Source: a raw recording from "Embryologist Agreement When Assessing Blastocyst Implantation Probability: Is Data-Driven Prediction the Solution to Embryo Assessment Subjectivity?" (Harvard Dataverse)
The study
The collection was made to compare how embryologists and a data-driven model grade videos of human IVF embryos for implantation probability. Each recording shows one embryo. There are no treatment or control groups, and this embryo's grade and outcome are not given.

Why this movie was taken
It is one recording of the set, not chosen for any particular event, and may be uneventful. One living human embryo is filmed in a round culture microwell of a time-lapse incubator (EmbryoScope-type, inferred). Grey is label-free transmitted light at a single focal plane, so parts out of focus may be missed; the large bright ring is the wall of the well. 469 frames, about 15.1 min apart and slightly uneven, run from 0.4 to 117.8 h on the instrument's clock (zero not stated; inferred to be insemination). Frame 100 = 25.2 h, 200 = 50.3 h, 300 = 75.4 h, 400 = 100.6 h. A later stretch with no embryo in view was cut. Pixel size, insemination method and culture conditions are unknown; no stimulus is recorded. The video was compressed and shrunk, its corner labels blanked, and it was not registered; abrupt whole-field shifts in position, focus or brightness are probably instrument or dish handling.

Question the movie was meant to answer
What visible changes does this embryo undergo during culture, and when?

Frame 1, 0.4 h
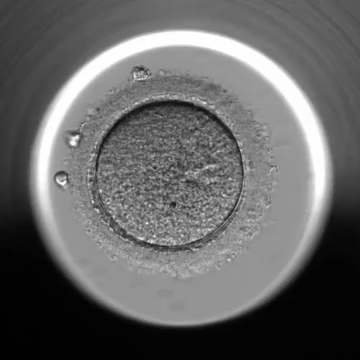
The system is a single human egg, presumably just inseminated, still one cell and carrying the stores for the first days of development. Its granular cytoplasm holds the maternal mitochondria, proteins and mRNAs; around it lies the zona pellucida, the glycoprotein coat that sperm must cross and that later holds the blastomeres together. A few rounded cells or fragments on the outer zona are probably leftover cumulus or corona cells. So little cumulus this early suggests the egg was stripped for sperm injection, though the method is not recorded.

In human zygotes generally, sperm-triggered calcium oscillations complete meiosis II, a second polar body is released, and two pronuclei form and later break down before the first cleavage at about a day. Maternal products drive the early divisions until the embryonic genome takes over, mainly around the 4- to 8-cell stage; compaction and a blastocyst may follow. The recording asks which of these steps this embryo reaches, and when.

At 0.4 h the egg is round and undivided and nearly fills its coat, leaving only a slim perivitelline space. No pronuclei are visible, as expected this early, and no polar body is clear in this plane, so fertilization cannot yet be confirmed.

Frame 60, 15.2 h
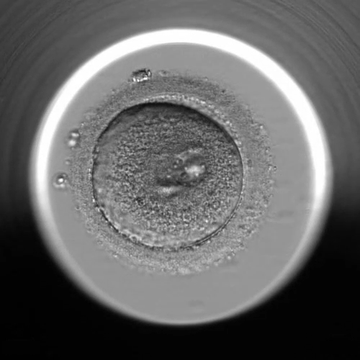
The egg has become active and is probably a zygote assembling its pronuclei. A second smooth, granule-poor area appears near the middle of the cytoplasm by about 6 h, beside an off-centre one that overlaps a pale streak already present at 0.4 h. By about 11.5 h the off-centre area has a round outline, as a pronucleus would, and by 12.5 h the two lie side by side, where they remain to 15.2 h. This fits egg and sperm chromatin being enclosed in nuclear envelopes and drawn together; in human zygotes, dynein does this along microtubules from the sperm-derived centrosome. The second area is still blurred in this plane, so I can firmly outline only one pronucleus so far.

From about 10 h, and clearly by 12.7 h, the granules also withdraw from the cortex, leaving a clear outer band, broadest on the side away from the pronuclear area. This is the cytoplasmic halo, probably mitochondria and other organelles moving inward on the same microtubules. The cell remains undivided, and no polar body is clear.

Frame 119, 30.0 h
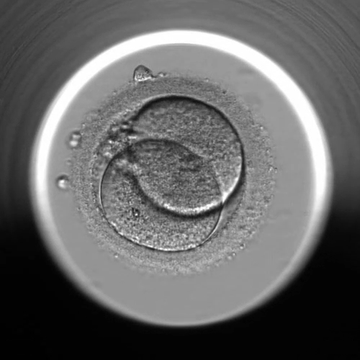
The zygote has completed its first mitosis and is now a two-cell embryo. From about 16 to 20 h two rounded outlines adjoin each other near the middle of the egg, with small round bodies gathered along their shared side. This fits two pronuclei whose nucleolar precursor bodies line up where they touch, and it is the best sign of fertilization so far, though a hidden extra pronucleus cannot be excluded in one plane. Between 20.2 and 20.7 h both outlines fade, granules spread back to the cortex and the halo disappears together. That fits Cdk1-driven entry into mitosis, with nuclear envelope breakdown and microtubule reorganization dispersing the organelles. A bright patch outlasts the outlines, so it was probably not itself a pronucleus.

The furrow indents one side at 23.2 h and two similar-sized blastomeres are present by 23.5 h, so an actomyosin ring presumably cut the cell within about half an hour, some 2.5-3 h after the envelopes went. Their lens-shaped overlap is one cell seen through the other, not a third cell. At 24.2-24.5 h a cluster of small fragments forms at one end of the cleavage plane, probably cytoplasm pinched off by an unstable cortex, and persists to 30.0 h. One blastomere inherits a dark inclusion already present in the egg, perhaps a lipofuscin-like body.

From 25.0 to 30.0 h the blastomeres round up without dividing again, consistent with interphase, though no nuclei are clear.

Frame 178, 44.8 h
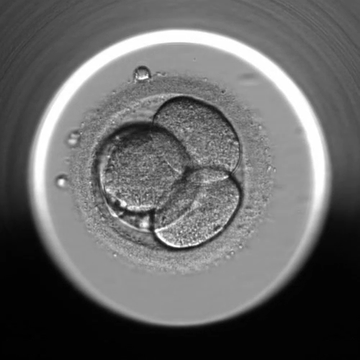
Both blastomeres have gone through the second mitosis, and the embryo is now at the four-cell stage. It is still two-celled at 34.0 h. At 34.3 h both blastomeres are indented by a furrow in the same frame, and by 34.5 h two separate daughters lie on one side and two overlapping outlines on the other, which I read as stacked blastomeres. Size agrees: each outline is about what halving a two-cell blastomere would give. The sister cells therefore divided within about 15 minutes of each other, some 11 h after the first cleavage, so their cycles were closely synchronous.

From 34.5 to 44.8 h the cells rearrange slightly and the daughter nearest the stack broadens, probably as mitotic cortical tension relaxes, but none visibly divides. In human embryos this long third cycle is when embryonic transcription rises, which the movie cannot show. The old fragment cluster is gone from its site, while small bodies now lie beside the stack; they may be displaced, partly resorbed or newly shed.

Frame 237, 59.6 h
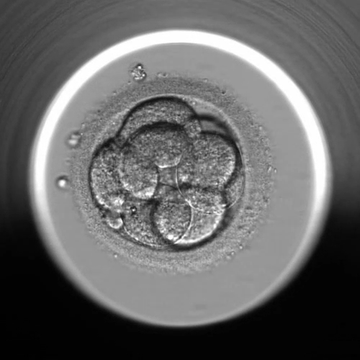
The embryo has gone through its third round of cleavage and is now at about the eight-cell stage, dividing a fixed cytoplasmic volume into smaller cells without growing. A stacked blastomere has probably split by 46.1 h, doubled outlines show in the two unstacked cells at 46.8 h, and by 48.3 h the other stacked cell has separated too. Overlap prevents an exact count, but four cells dividing one after another within about 2.5 h fits the rise and strengthens the earlier four-cell reading. This round is looser than the second, when both sisters furrowed together.

By 49.8 h smaller cells occupy every side, and from 52.1 to 59.6 h division slows or pauses, with no further clear cleavage. The blastomeres shift and some broaden, probably as cortical tension relaxes and they settle against neighbours. Distinct borders and a central gap show that the embryo has not compacted; in human embryos, E-cadherin adhesion and actomyosin contractility later draw the cells together. A few small fragments persist at one edge.

Outside the zona, one probable cumulus cell breaks into granular pieces from about 52 h, likely dying; this is separate from the embryo's development.

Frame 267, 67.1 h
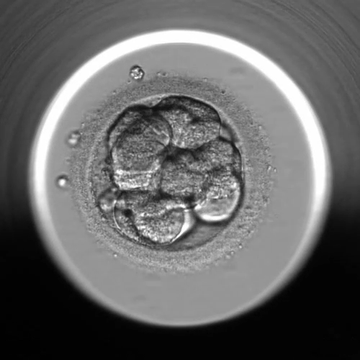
The embryo has entered its fourth round of cleavage, dividing beyond eight cells into a more tightly packed group. From 59.6 to 62.1 h the blastomeres shift and reshape around the central gap without a clear division. By 63.4 h many smaller cells have replaced several of the large ones and the gap is covered or filled. So several blastomeres divided within about 1.3 h, again fairly synchronously, ending the pause that followed the third round. Overlap prevents a count; more than eight is likely, but I cannot say that all divided.

From 64.6 to 67.1 h the cells broaden and press together, some borders become harder to follow, and the group pulls away from parts of the zona. This could be the start of compaction, with E-cadherin contacts and cortical actomyosin drawing cells together, but relaxation and rearrangement after mitosis would look similar. Several rounded outlines remain distinct, so compaction is not complete. Small fragments stay at the edge, outside the main cell group, and a dark inclusion persists in a peripheral blastomere.

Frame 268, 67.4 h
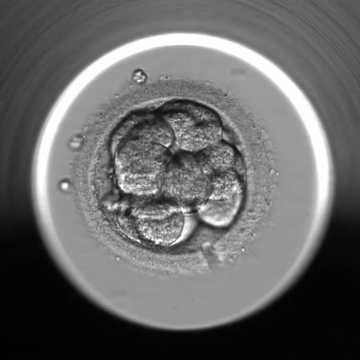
The zona pellucida has probably just been opened artificially, while the embryo inside carries on little changed. Within this one 15-minute interval a narrow, sharp-sided channel appears across the coat, beside the widest part of the perivitelline space. The zona was unbroken there at 67.1 h. The abrupt, local cut, together with a shift of the dish, suggests laser-assisted hatching on day 3, although no procedure is recorded. A laser would melt the zona glycoproteins locally, and aiming at a cell-free gap would spare the blastomeres. Natural hatching is unlikely, because there is no expanded blastocyst pressing on the coat. I cannot tell whether the channel goes all the way through.

The nearby blastomeres keep their outlines and granular cytoplasm, with no visible lysis or clear cell loss, and no division is seen. Slight reshaping and the altered fragments at the edge may reflect handling or focus. In other embryos, such a breach lets cells escape later through a small hole, often before the zona has thinned.

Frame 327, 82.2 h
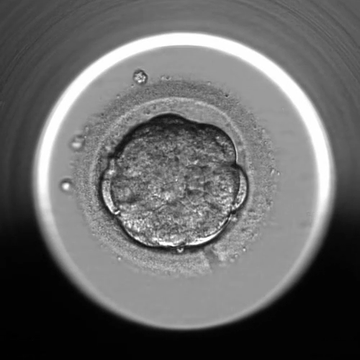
The embryo has compacted into a morula, in two steps with an apparent round of division between them. By 72.4 h most blastomeres have flattened together and lost their visible borders, while a few at one side stay round. By 74.7 h these have flattened against the mass too, one spread thinly along its edge, confirming the compaction suspected at 67.1 h. E-cadherin adhesion and contractile cortical actomyosin probably drive this.

From about 75.9 h borders return, and by 76.7 h a large rounded cell stands out at the margin. By 76.9-77.4 h smaller cells have replaced it and many others are round across the embryo. Replacement of a rounded cell by smaller ones favours mitosis, when dividing cells stiffen and reduce their contacts, over a simple relapse in adhesion, although overlap hides most of the cells. Cells reseal by about 79.5 h, and by 82.2 h the mass is smoother and has withdrawn from much of the zona. In other human embryos, compaction accompanies outer-cell polarization, preparing for trophectoderm; polarity is invisible here.

Thin lobes at the sides may be incompletely integrated cells, and small fragments stay excluded. No cavity is visible. The zona channel persists, with no cells escaping.

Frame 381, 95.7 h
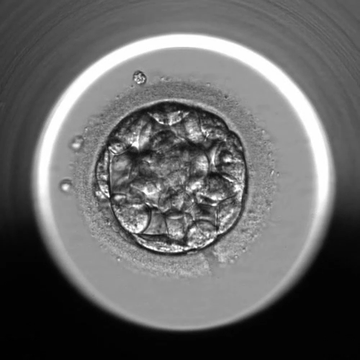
The morula has begun to cavitate and is becoming an early blastocyst. Until 89.0 h it stays sealed, with marginal lobes flattening or shifting. At 91.2 h several outer cells bulge out, consistent with mitotic rounding or brief loosening. By 93.5 h individual borders have returned across the mass, and by 95.7 h clear, angular spaces separate many cells while the whole embryo has swollen to fill most of its coat. Decompaction alone would explain the borders but not so well this swelling, so fluid is probably accumulating. In mammalian embryos, outer cells sealed by tight junctions pump sodium inward with Na+/K+-ATPase and water follows; in mouse, small lumens then merge into one cavity.

No single cavity or distinct inner cell mass is clear yet. A thin lens-shaped body outside a straight cell border may be a cell or fragments left out of the epithelium. The zona is still thick, and no cells emerge through its channel.

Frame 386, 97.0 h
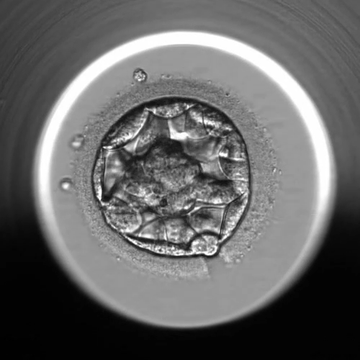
The embryo is inflating as a blastocyst, which confirms that cavitation had begun by 95.7 h. In 1.3 h the clear spaces between cells widen steadily, and several seem to join into a broader space around a central granular mass. The embryo widens by roughly 3-4%, about 11% in volume if spherical, so fluid is entering rather than just being redistributed. Fluid pressure probably opens cell contacts and stretches the outer cells, which flatten into a trophectoderm-like rim as notches in the outline smooth out. Thin bridges still link rim and center, so the cavity is incomplete. The central mass may include future inner cell mass, but could also be wall cells seen face-on.

The lens-shaped body now lies flush with this rim, so it is more likely an outer cell than excluded material.

Beside the zona channel, a cell that was already round at 95.7 h stays round and bulges into the channel's inner mouth by 97.0 h. Pressure is probably pushing it into this weak spot, possibly the first step of hatching, so the breach is open at least on its inner side.

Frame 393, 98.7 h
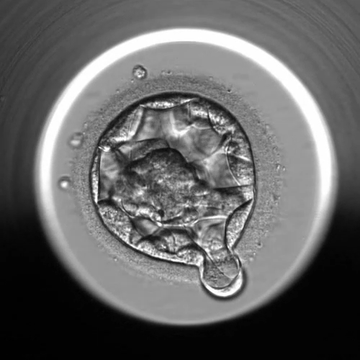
The blastocyst has begun hatching through the zona channel, so the breach is open all the way. The rounded cell at its mouth leads the way, protruding further from 97.2 to 97.7 h. By 98.2 h a larger, clearer bulb lies outside, joined by a narrow neck. It then changes little to 98.7 h, so most of the herniation took about an hour. Clear space reaches the neck and borders cross the bulb, suggesting that stretched trophectoderm, possibly several cells with some cavity fluid, has been pushed out rather than one cell lost.

The embryo inside the coat still widens by about 5% and does not collapse, so fluid pumping probably outpaces any pressure relief and the epithelium remains sealed. The zona is still thick, making this assisted escape rather than hatching after natural thinning.

The clear spaces broaden further, and the granular mass becomes more sharply outlined, strengthening its reading as a future inner cell mass. Bridges still cross the cavity. By 98.7 h rim cells beside the neck bulge inward, perhaps crowded or pulled toward the opening.

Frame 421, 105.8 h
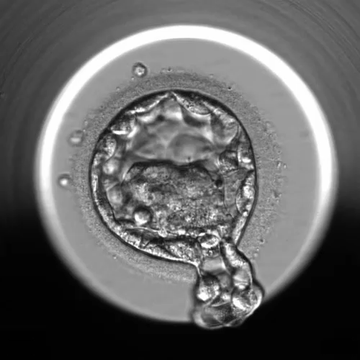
The blastocyst is hatching in pulses, inflating, partly deflating, then refilling and pushing more of its wall through the breach. The bulb enlarges to 100.0 h and shrinks slightly, then between 101.5 and 102.2 h it collapses into crowded lobes as the cavity narrows and the rim cells thicken. This fits a brief leak between trophectoderm cells, perhaps where mitosis or the tight neck strains their junctions, along with actomyosin contraction. By 103.0 h the bulb has reopened, so the epithelium probably resealed and kept pumping. The outer edge of the encased part stays against the coat throughout, so fluid is lost without the whole embryo shrinking away. After a smaller dip at about 104.5 h, the herniation is longer by 105.8 h, with several cells around clear space, confirming that it is multicellular.

The rim now has more, smaller bulging cells, suggesting trophectoderm division, though contraction also rounds cells. The cavity gathers on the side away from the breach, while the granular mass, probably inner cell mass, broadens toward the neck but remains inside. Some earlier "bridges" were probably wall-cell borders seen face-on. From about 103.0 to 103.8 h a string of small bright bodies lies between the mass and the neck, probably blebs or fragments of a dying cell freed around the time of the collapse. A round body beside the mass could be a mitotic, dying or excluded cell.

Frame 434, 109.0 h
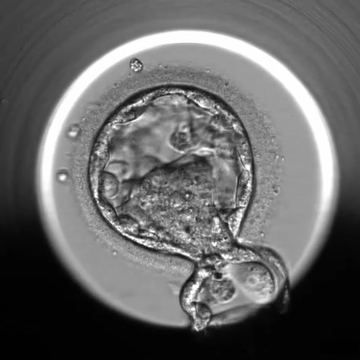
The blastocyst is refilling and pushing its expansion out through the breach. Most of the change is early: from 105.8 to 106.3 h the compact hernia opens into a thin-walled, fluid-filled sac, and by 106.8 h many of the bulging rim cells inside the coat have flattened, so much of their earlier rounding was probably contraction rather than division. Flattening is not uniform. From about 106.8 h the rim on the hernia's side, away from the neck, bunches into a thick cluster of rounded cells, and a granular round cell projects from it into the cavity and remains there at 109.0 h; local contraction, division or cell exclusion could explain it. The part inside the zona does not widen, suggesting the stiff coat confines it while pumped fluid stretches the freed trophectoderm. I cannot trace the sac's far wall in the dark beyond the well edge.

From about 108.0 h the probable inner cell mass is drawn from a broad block into a wedge tapering to the neck. Fine strands there suggest tension from attached trophectoderm, although flow or a turned embryo could contribute. It has not clearly passed through. In other embryos a narrow opening can pinch this tissue. Between 108.5 and 109.0 h the encased part also begins to shift away from the hernia relative to the well, by roughly 5% of its width, perhaps because the sac now presses on the well wall.

Two large rounded cells now stand out in the sac, one with a nucleus-like ring. The round body formerly beside the mass is no longer visible there.

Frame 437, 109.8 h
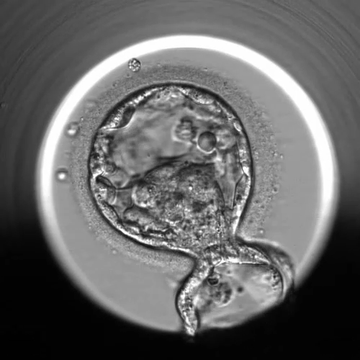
The blastocyst keeps stretching its herniated trophectoderm while most of the granular mass, probably inner cell mass, stays inside the coat. A rounded cell at the sac's tip flattens into the wall between 109.3 and 109.8 h, and the wall lengthens slightly, as expected if fluid pressure holds the epithelium taut. Over the same interval the encased part keeps moving away from the hernia relative to the well, by about 4% of its width, consistent with a filling sac bracing on the well wall. The large pale cell with the nucleus-like ring also loses its distinct outline. It was probably a wall cell seen partly face-on, rather than a free rounded cell, though focus may contribute.

At the neck, strands beside the mass line up along the route out from 109.3 h, and granular tissue becomes more continuous across the opening by 109.8 h. This suggests continued traction, but I cannot tell whether inner cells or only trophectoderm occupy the passage.

Inside the zona the cavity stays open, although some rim cells thicken, perhaps through local contraction. A smooth round body appears beside the granular round cell by 109.8 h; it could be a mitotic, dying or excluded cell, or one newly in focus.

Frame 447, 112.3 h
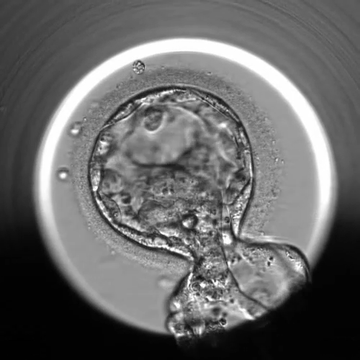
The blastocyst is now feeding granular tissue through the breach, so hatching has moved beyond stretched trophectoderm alone. Until 110.3 h a cell band separates the neck from the sac's clear space. At 110.5 h the encased part jumps back toward the hernia by about 4% of its width while the well stays still, and by 111.0 h the band has tilted and broken up and one side of the sac wall has bunched into rounded lobes. Together these suggest a small deflation of a sac that had been braced on the well wall, with local contraction or folding, though focus also changes. Rounded cells then occupy the neck at 111.5-111.8 h, and by 112.3 h a continuous granular column runs from the mass into a wider hernia. Cavity pressure and trophectoderm traction probably drive this. The column may include inner cell mass, but trophectoderm folded into the neck could look similar. Much granular tissue remains inside, where the rim cells become thinner.

The smooth round body drifts down the side toward the neck from 109.8 to about 111.0 h, suggesting a free or loosely held cell carried by flow or tissue movement. I cannot follow it reliably afterwards. Dark specks in the sac may be debris from dying cells.

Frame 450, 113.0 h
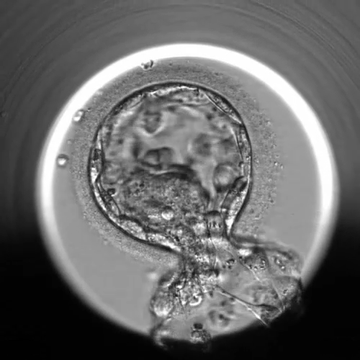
The hatching blastocyst is rearranging rather than simply pushing more tissue out, and the probable inner cell mass stays largely inside the coat. From 112.5 to 113.0 h the broad granular band condenses into a domed mass on one side of the neck, while clear space opens on its other side, crossed by fine strands that converge on the opening. The strands are probably trophectoderm stretched by traction from the hernia. A small bright round body beside the mass shifts away from the neck, so inner tissue is not all flowing outward. That weakens my reading that the column carries inner cell mass; folded trophectoderm is at least as likely.

Outside, the column breaks into a knot of granular cells with radiating strands. One sac lobe loses its smooth, taut outline and gains straight creases as the opposite side spreads, suggesting local deflation or folding. The encased part also moves away from the hernia relative to the well, perhaps because the sac presses against the well wall. Changing focus could exaggerate some of this.

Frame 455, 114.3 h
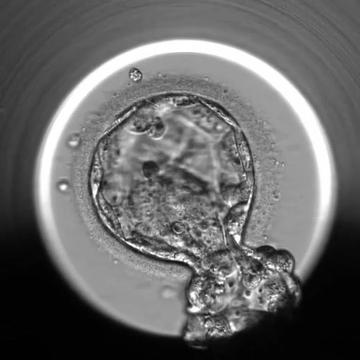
The hernia has partly collapsed, probably because cavity fluid escaped between trophectoderm cells and their actomyosin then contracted. An early sign comes by 113.3 h, when the sac wall beside the zona thickens into a row of rounded cells. The sac nonetheless stays open until 114.0 h. Within the next 15 minutes its smooth walls bunch into crowded, rounded lobes and much of its clear space disappears. That speed fits deflation rather than division; a focus change alone would not reshape the outline.

Inside the zona the loss is milder: the cavity remains, but the trophectoderm draws into straight segments, pulls slightly off the coat in places and shows creases, consistent with falling pressure. The encased part moves back toward the hernia, supporting my guess that the full sac had been pushing against the well wall. A taut strand still runs through the neck.

The probable inner cell mass stays mostly inside but loses its domed edge, perhaps from slackened walls or focus. A dark round body at its border, distinct from 113.5 h, may be a dying or excluded cell.

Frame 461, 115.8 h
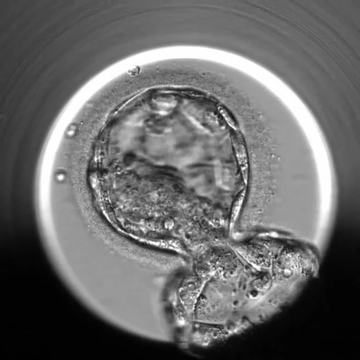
The blastocyst is reinflating its hernia, so the leak has probably resealed while trophectoderm ion pumping continued to draw in water. Clear space returns quickly: the crowded lobes start to part by 114.5 h, and by 114.8 h an open chamber is crossed by strands fanning from the neck. Widening is then slower, and by 115.8 h the outer wall is smoother and broader. The lobes were therefore mainly contracted trophectoderm rather than new or dying cells, although dark specks in the sac may still be debris.

The encased part does not widen, although the bulging cell beside the neck flattens by about 115.0 h. It again shifts away from the hernia relative to the well, further support for the sac bracing on the well wall.

The probable inner cell mass regains a distinct edge and stays mostly inside. Granular tissue fills the neck, and from 115.0 h a rounded, smooth-bordered granular lump faces the sac's cavity. It could be inner cell mass partly drawn through the breach, or folded trophectoderm; I cannot distinguish them.

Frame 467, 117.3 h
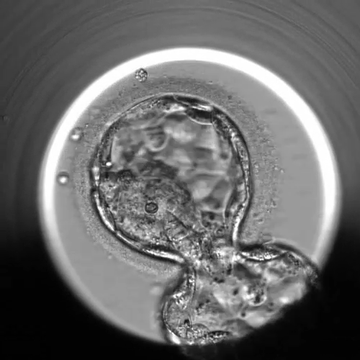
The blastocyst keeps stretching its hernia until about 116.8 h, then probably deflates slightly. From 116.0 to 116.8 h the sac's chamber stays open while a bulging wall cell beside the breach flattens into a lens, as expected if fluid keeps pressing on the trophectoderm. By 117.0 h the sac wall is indented beside the neck, crowded outlines replace much of the open chamber, and the encased part has moved toward the hernia, as in the earlier collapse. A focus shift at the same step exaggerates the change, so a large leak is unproven.

Inside the zona, clear space reaches toward the neck by 116.5 h, and by 117.0 h the probable inner cell mass has rounded from a wedge into a dome on one side, perhaps as traction eased. Most of it remains inside. The granular lump in the sac loses its smooth border, favouring folded trophectoderm over extruded inner cells.

A rim cell opposite the breach rounds at 116.3 h, then flattens without visible division. A ring-bordered body in the mass, distinct from 116.0 h, could be a vacuole or dying cell.

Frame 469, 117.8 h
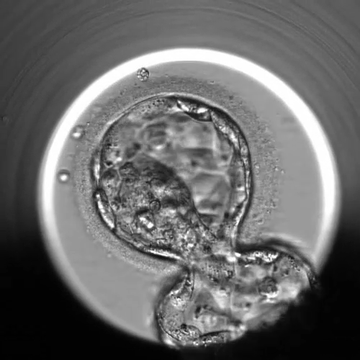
The blastocyst is pulling its hernia taut again, and the recording ends with hatching incomplete. Between 117.5 and 117.8 h the sac's lobe beside the breach bulges outward, consistent with modest refilling by trophectoderm pumping. Over the same step the probable inner cell mass changes from a dome into a wedge, its edge running in one smooth line to the neck. Traction through the attached trophectoderm probably returned, supporting my reading that the previous rounding reflected brief slackening. Granular tissue still fills the passage, but most of the mass remains inside the coat and I cannot show that inner cells have left.

Beside the ring-bordered body, about three bright round bodies appear within the mass by 117.5 h and give way to an irregular bright patch by 117.8 h. They could be blebs or fragments of a dying cell, or vesicles; changing focus prevents a firm choice. In the sac, a round granular body becomes clearer and could be a rounded or dying cell. Neither sign shows that the embryo as a whole is failing: its cavity stays open.

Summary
A human embryo runs first on egg stores, cleaving without growth, then builds an epithelium that pumps fluid. Here the single cell (0.4 h) formed two adjoining pronucleus-like outlines, best seen at 16-20 h, which vanished by 20.7 h. It became two cells at 23.5 h and four by 34.5 h, both sisters furrowing together. It was about eight-celled by 48-50 h and dividing again by 63.4 h. Adhesion and cortical contractility probably then compacted it. The blastomeres flattened together by 72.4-74.7 h, loosened from 75.9 h, probably to divide, and resealed by 79.5-82.2 h. Fluid spaces opened by about 95 h, probably through trophectoderm ion transport with water following.

A channel, probably laser-made, appeared in the zona at 67.4 h. The inflating blastocyst pushed a cell into it by 97.0 h and a bulb through it by 98.2 h, while the coat was still thick. The hernia then grew in pulses of filling and partial collapse. At 117.8 h hatching was incomplete, with most of the probable inner cell mass still inside, drawn toward the neck.

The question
The movie answers the question partly. It clearly shows the progression from one cell through cleavage, compaction and cavitation to herniation: undivided at 0.4 h, multicellular with distinct blastomeres at 67.1 h, a cavity and first bulb at 98.7 h, and a large hernia at 112.3 and 117.8 h. The first two cleavages are timed to about a quarter hour. Later cell counts are approximate because cells overlap in one focal plane. Two pronuclei are likely, but a second polar body was never seen, so normal fertilization is inferred. The movie cannot establish the inner cell mass's identity, whether inner cells left the coat, or implantation potential. The zona opening means hatching time does not reflect unaided hatching.

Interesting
First, the blastocyst herniated within about 3 h of visible cavitation, and its inner mass later tapered into the neck. Another embryo of the set, with no visible breach, had instead expanded widely inside its coat by about 105 h. The narrow opening may release trophectoderm early yet trap inner cells. In mouse, 10-micron laser holes raised hatching but lowered complete hatching, while 20-micron holes raised complete hatching [PMC3606362]. Herniation is certain here, trapping only possible. Varying the opening size in donated research embryos, with live membrane imaging and later NANOG and GATA3 staining, would test this.

Second, the compacting embryo loosened from 75.9 h and resealed within about 3.5 h. A rounded marginal cell was replaced by smaller ones during this, so mitotic rounding is the better explanation, but weakened adhesion could contribute. Live chromatin and membrane imaging in three dimensions would separate them.

Third, the hernia lost its clear space within about 15 minutes at 114.0-114.3 h and reopened by 114.8 h, while the encased cavity changed less. The encased part moved away from the hernia as the sac filled and jumped back at 110.5, 114.3 and 117.0 h, as if the sac braced on the well wall and then gave way. Local contraction may squeeze or vent fluid from the freed wall. Deflation is likely; its trigger is unknown, as the mechanism of human blastocyst collapse still is [PMC10546075]. Cavity dye with junction and myosin reporters would show whether leakage precedes contraction.

